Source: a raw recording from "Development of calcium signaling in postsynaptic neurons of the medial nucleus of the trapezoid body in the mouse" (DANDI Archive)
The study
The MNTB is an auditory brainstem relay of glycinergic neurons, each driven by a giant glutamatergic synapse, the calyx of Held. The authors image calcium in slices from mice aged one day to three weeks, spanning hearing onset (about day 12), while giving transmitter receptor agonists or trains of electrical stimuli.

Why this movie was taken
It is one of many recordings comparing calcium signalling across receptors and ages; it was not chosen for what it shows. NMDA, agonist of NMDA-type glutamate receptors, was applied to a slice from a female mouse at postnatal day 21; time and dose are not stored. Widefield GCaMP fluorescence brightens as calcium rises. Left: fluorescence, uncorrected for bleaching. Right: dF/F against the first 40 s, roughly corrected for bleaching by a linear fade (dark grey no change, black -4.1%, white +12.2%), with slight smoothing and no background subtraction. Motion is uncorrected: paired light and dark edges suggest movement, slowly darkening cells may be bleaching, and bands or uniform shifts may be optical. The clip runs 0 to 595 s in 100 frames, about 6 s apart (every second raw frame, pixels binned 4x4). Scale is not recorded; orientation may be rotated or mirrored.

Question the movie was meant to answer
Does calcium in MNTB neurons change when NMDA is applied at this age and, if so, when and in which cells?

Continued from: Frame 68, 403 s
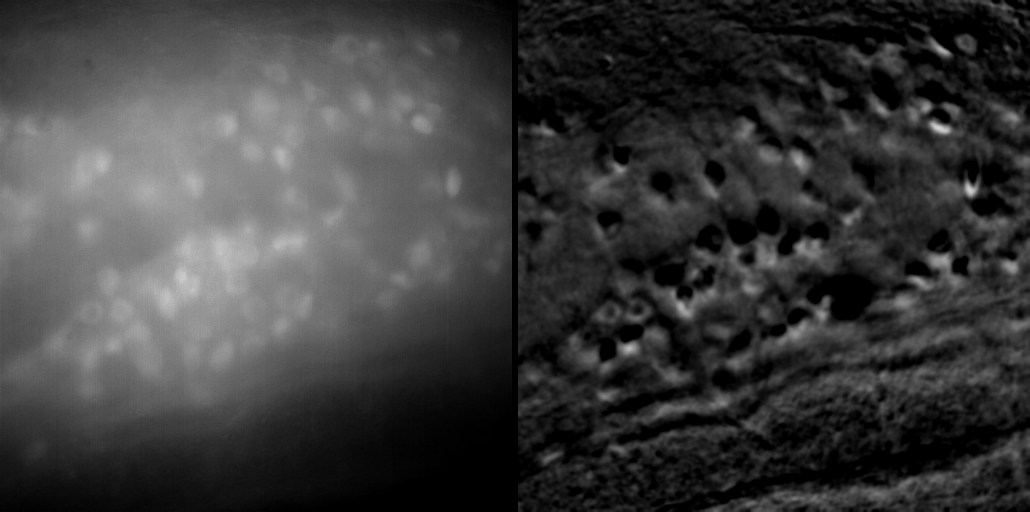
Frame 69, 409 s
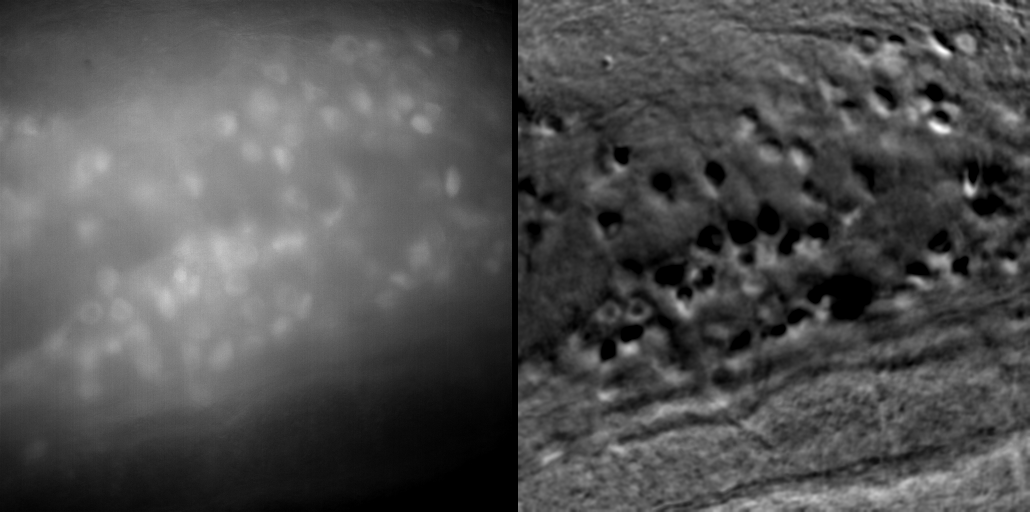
The MNTB neurons still show no new calcium rise at 409 s. Across the main cluster the somata keep their dark and light flanks, the two ringed cells keep their rings and the dark smear does not recover. The last soma to respond in the main cluster keeps most of its gain, so it has not yet returned to rest. The somata near the far margin look lighter only along with the tissue around them, so they are not candidate responders.

The bands along both field edges rebound within this one step, while somata and haze in the strip between them change by only about 0.2%. As before, the bands follow straight lines and not anatomy, so this is optical. Because the haze regains little of what it lost at 403 s, slow bleaching that the linear correction misses probably contributes, and this could also hide a weak, sustained neuropil rise.

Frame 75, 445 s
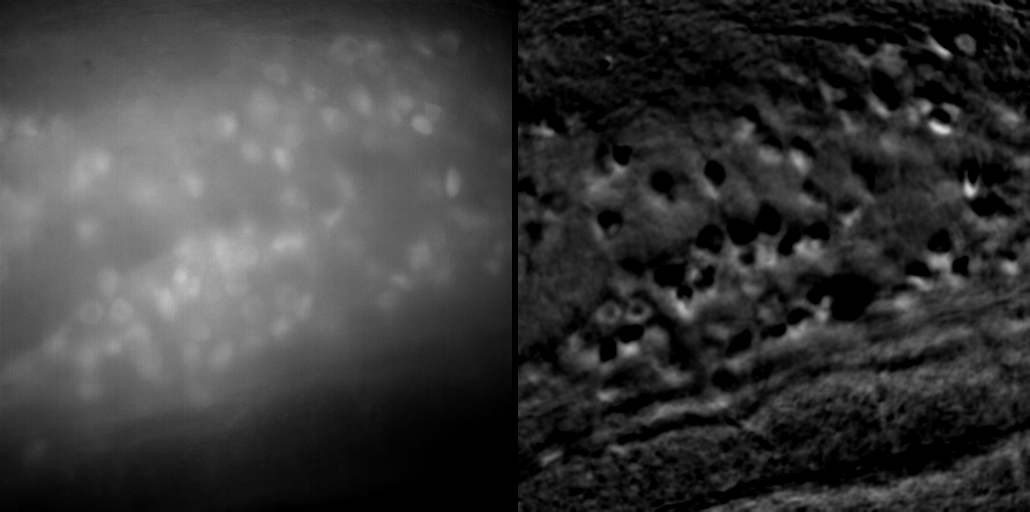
The clearest cellular change between 409 and 445 s is a recovery: the round soma in the main cluster that had stayed raised since about 319 s loses over 1% against its surroundings. Calcium entry there has probably weakened, letting pumps and exchangers bring the cell down, although a focus change could contribute. Its neighbouring patch does not follow and drifts slightly higher, which is slow enough to be a cell coming into focus.

No soma newly brightens as a whole, and the dark and light flanks, the dark smear and the two ringed cells stay as they were, so no further current through NMDA receptors or voltage-gated channels is detectable.

The edge bands darken at 427 s, recover at 433 s and darken again by 445 s. GCaMP can follow calcium changes within 6 s, so speed alone does not rule calcium out, but straight bands that take the same fraction from all tissue are optical. The haze shows no sign of dendritic calcium building up.

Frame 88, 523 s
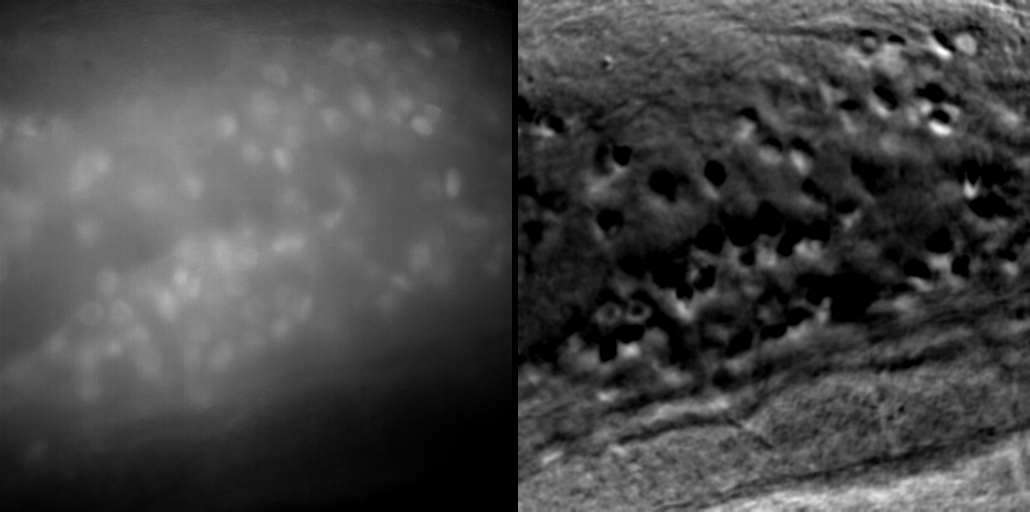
The MNTB neurons show no clear new calcium response from 445 to 523 s. The round soma in the main cluster has nearly finished its decline by about 450 s and then levels off. At 505 s a blurred, soma-sized area in the cluster brightens by about 0.8% and stays up; it could be weak calcium entry in a deeper cell, but a focus change can look the same. The two ringed cells and the dark and light flanks stay essentially as they were, and the isolated early responder looks lighter at 523 s only because the tissue around it lightens too.

The edge bands stay dark until 517 s and rebound by 523 s, again in straight lines regardless of tissue, so this is optical.

Meanwhile tissue in the main cluster dims by about 1% in dF/F, and dark somata begin to merge because more of them and the haze around them reach the bottom of the dF/F range. Bleaching missed by the linear correction or falling illumination can explain this slow, shared fall. A weak sustained response could go unseen there.

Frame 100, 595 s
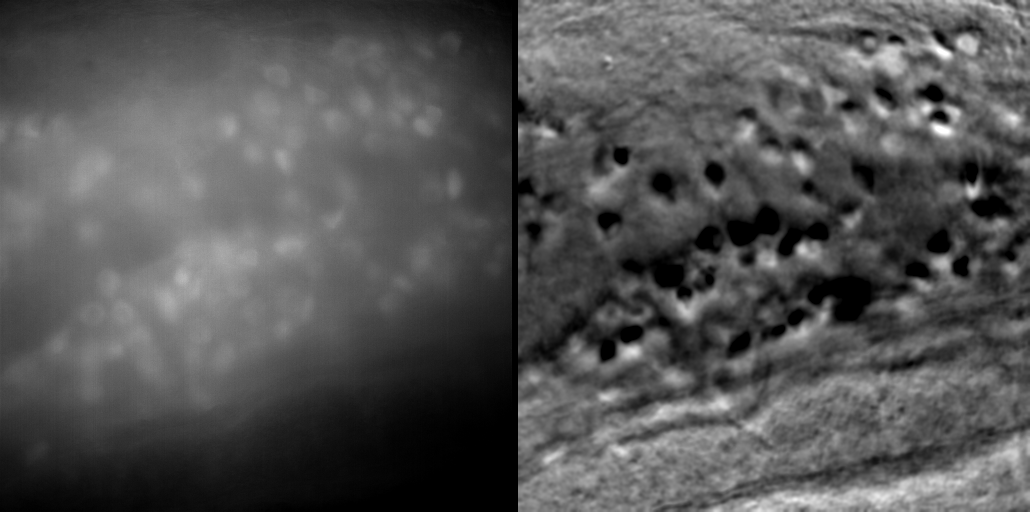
The MNTB neurons end the recording without further clear calcium rises. Between 535 and 559 s the haze lifts by about 2% in dF/F and holds to 583 s before slipping slightly, while no soma brightens as a whole. The lift is nearly the same fraction in bright and dim tissue, so slightly more excitation light, with a bleaching correction that no longer fits, is more likely than late neuropil calcium. As the haze lifts off the bottom of the dF/F range, the merged dark areas separate back into single somata, which stay dark. The edge bands come and go independently and remain optical.

Over 595 s, calcium probably rose in at least seven somata, scattered through the nucleus and staggered in time: three from about 150 s, then single cells near 222, 240, 258 and 276 s, and perhaps an eighth from 288 s. Most somata never responded, and two cells lost their sensor. That fits a sparse, unsynchronized NMDA response at day 21, but without a drug time or a blocker it cannot be proved.

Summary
MNTB principal neurons are glycinergic relay cells, each driven by a calyx of Held, mainly through fast AMPA receptors. NMDA receptors could admit calcium directly or by depolarizing the cell, but Mg2+ blocks them near rest, and other studies disagree on how much of their current survives maturation (both views are cited in PMC5541344). Here most somata never brightened as a whole. A minority did, one after another: three scattered cells rose 1.5 to 2% from about 150 to 174 s, then single cells peaked at 222, 240, 258 and 276 s (about 2 to 4%), and one more rose from 288 s and recovered after 400 s. Several decayed within 20 to 60 s; others held a plateau for minutes. Two further cells abruptly and permanently lost their fluorescence, one at 12 to 36 s and one after 222 s. The slice crept steadily in one direction and lost focus, which explains the paired flanks and much of the slow darkening. Straight bands along the field edges dimmed and recovered by the same fraction in all tissue and are optical. The slow rises and falls of the haze were also nearly uniform across tissue, so they are mainly light and bleaching.

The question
Yes, in part. Calcium probably rose in at least seven somata scattered through the nucleus, with clear rises starting between about 150 and 290 s. Before that there was only one weak candidate, near 96 s. There was no synchronous, nucleus-wide response. In a day 7 NMDA recording most somata rose together at about 180 to 205 s, so a large response is detectable in such slices. Two other day 21 NMDA recordings showed few or no clear transient rises, and AMPA in this mouse gave many staggered ones. The timing fits a sparse NMDA response at day 21, but spontaneous activity is not excluded because drug time and dose are unknown. Small rises in dim, blurred or off-scale cells could be missed.

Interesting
1. Responding cells rise one by one, tens of seconds apart, and some neighbours answer in sequence. Cells may differ in remaining NMDA receptors or in threshold, or the drug may reach them at different times. The rises are fairly sure, their cause is not. Test with timed, repeated NMDA, low Mg2+, APV and tetrodotoxin, plus patch recording of single responders.

2. A large margin soma brightens slowly by about 3%, then loses nearly 9% from 222 to 270 s and never recovers, while its neighbours hold. Membrane failure with loss of GCaMP is likely; NMDA toxicity is a guess, since another cell was lost in the same way by 36 s. In another day 21 NMDA slice several cells also vanished, mostly after 140 s, whereas the AMPA recording showed few such losses. Test with propidium iodide and vehicle or NMDA-blocker controls.

3. Brightly filled somata fade, while ring-like somata with dim interiors stand out more by 234 s. Slice drift is probably bringing deeper cells into focus; the filled cells might be damaged surface neurons with sensor in the nucleus, which is a guess. Swelling may contribute, because at least one slender soma looks wider with time. Test with repeated z-stacks, a calcium-insensitive dye and a viability stain.

